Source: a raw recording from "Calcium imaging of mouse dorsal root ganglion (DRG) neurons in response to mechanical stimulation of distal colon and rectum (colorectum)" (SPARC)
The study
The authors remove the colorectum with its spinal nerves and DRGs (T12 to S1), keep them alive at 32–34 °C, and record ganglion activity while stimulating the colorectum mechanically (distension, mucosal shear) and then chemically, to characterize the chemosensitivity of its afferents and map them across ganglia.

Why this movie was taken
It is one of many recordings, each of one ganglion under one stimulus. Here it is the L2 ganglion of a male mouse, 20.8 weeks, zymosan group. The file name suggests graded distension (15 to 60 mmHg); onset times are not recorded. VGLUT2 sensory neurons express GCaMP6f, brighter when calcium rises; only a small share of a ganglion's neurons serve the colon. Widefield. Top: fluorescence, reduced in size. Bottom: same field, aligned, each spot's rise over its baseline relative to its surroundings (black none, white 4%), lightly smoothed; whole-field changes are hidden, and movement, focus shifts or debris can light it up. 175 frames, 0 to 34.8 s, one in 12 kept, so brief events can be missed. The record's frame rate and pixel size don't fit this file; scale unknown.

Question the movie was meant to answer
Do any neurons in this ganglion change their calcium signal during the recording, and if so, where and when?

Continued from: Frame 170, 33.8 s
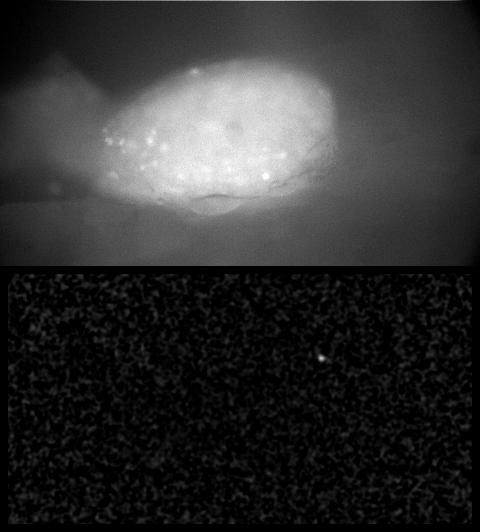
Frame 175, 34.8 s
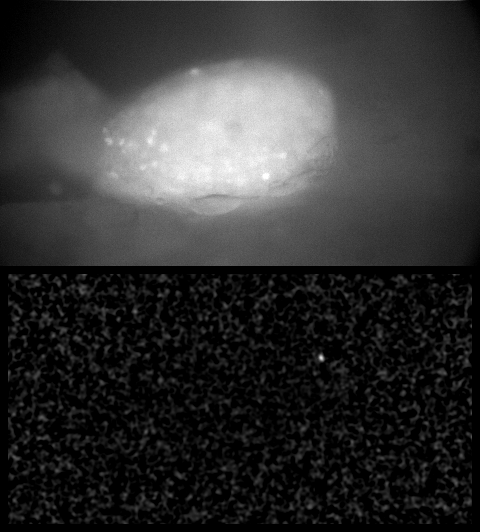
The responding neuron just inside the blunt end's margin still holds raised calcium as the recording ends, about 22 seconds after its rise began at about 12.6 s. Its compact spot stays in place through every sampled moment. At 34.8 s it is about 3.4% on the map, and over the last second its unclipped fluorescence averages 7.3% above rest, about a fifth below its level at 14 s. The signal is therefore falling, but far more slowly than this soma cleared its 9.4 s rise. Its slightly altered outline comes with stronger noise across the whole field, so it does not indicate a change in the cell.

A streak in the tissue beyond the tapered end at 34.0 to 34.2 s is gone by 34.6 s, again fitting slight movement or debris. No second soma rises convincingly above the noise at the end.

This ganglion therefore shows one clear, sustained responder, preceded by two smaller rises of the same cell and probably kept loaded by continued spiking. A colonic stretch afferent that adapts slowly would fit, but without a pressure trace or a full recovery, tonic spontaneous firing cannot be excluded, nor can zymosan's influence be judged.

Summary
This ganglion holds the cell bodies of sensory neurons. When the colon wall stretches, channels in afferent endings depolarise them, and spikes that invade the soma let calcium in, which GCaMP6f reports. Resting-bright somata near the tapered end and along one long edge showed no lasting rise. One neuron just inside the blunt end's margin rose three times: abruptly to about 3% above rest at 6.0 s, to about 5.6% at 9.4 s with recovery by 12 s, and from 12.6 s to about 9% by 14 s. It then stayed high to the end, sagging slowly to about 7.3%. Continued spiking, with entry nearly balancing clearance, probably explains this. The change map shows less because its zero lies about 2.5% above this cell's rest and its ceiling clips the peak. Weaker, brief signals at three other sites (near 1 and 16 s; 19.8 and 28.4 s; 27.6 to 29.0 s) may be sparse spikes in other somata. The dimming near the tapered end at 24.2 s was a passing shadow.

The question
Yes: one neuron, just inside the blunt end's margin, clearly changes its calcium signal. The movie answers whether, where and when clearly for this cell, and only partly for the rest. Its place is at rest at 0.0 to 5.8 s; at 9.4 s it holds a weak spot on the map; at 19.4, 25.6 and 34.8 s a compact, strong spot occupies the same place. The sustained rise begins at about 12.6 s and does not return to rest. Deep or sparsely firing cells could be missed. Times depend on an uncertain frame rate: at the 100 frames per second used in a similar preparation (PMC6513768), they would all shrink to 0.6 of those given. The movie cannot show whether distension or spontaneous firing drove the cell.

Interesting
1. Two rises that recover precede the sustained one in the same cell. I am confident of the cell and that this is calcium: position and size match, and the second rise decays with a time constant near 1.7 s. Spikes near threshold as pressure steps up would fit, as would irregular spontaneous firing. The unskipped frames, aligned to a pressure trace, would test this.

2. The cell holds its calcium for about 22 s and loses only a fifth. Slow clearance is unlikely, since it emptied within about 2.5 s earlier. No spike-sized steps stand out on the plateau; in other DRG somata they blur together above about 4 spikes per second (PMC6513768), so firing is probably faster than that. Splanchnic muscular afferents adapt faster than pelvic ones (PMC6288476), which makes steady stretch-driven firing less certain. Releasing the pressure, or blocking conduction in the nerve, would test it.

3. Distension may not be the driver. In a recording of this field labelled mucosal shear, the same place starts about 4% above its later level and falls to it over some 10 s; the order of the recordings is unknown. This could be spontaneous or after-discharge, or a cell sensitive to both stimuli. A long recording with no stimulus would tell. The resting-bright somata stay flat here; a brief high-potassium challenge would show whether they can respond.

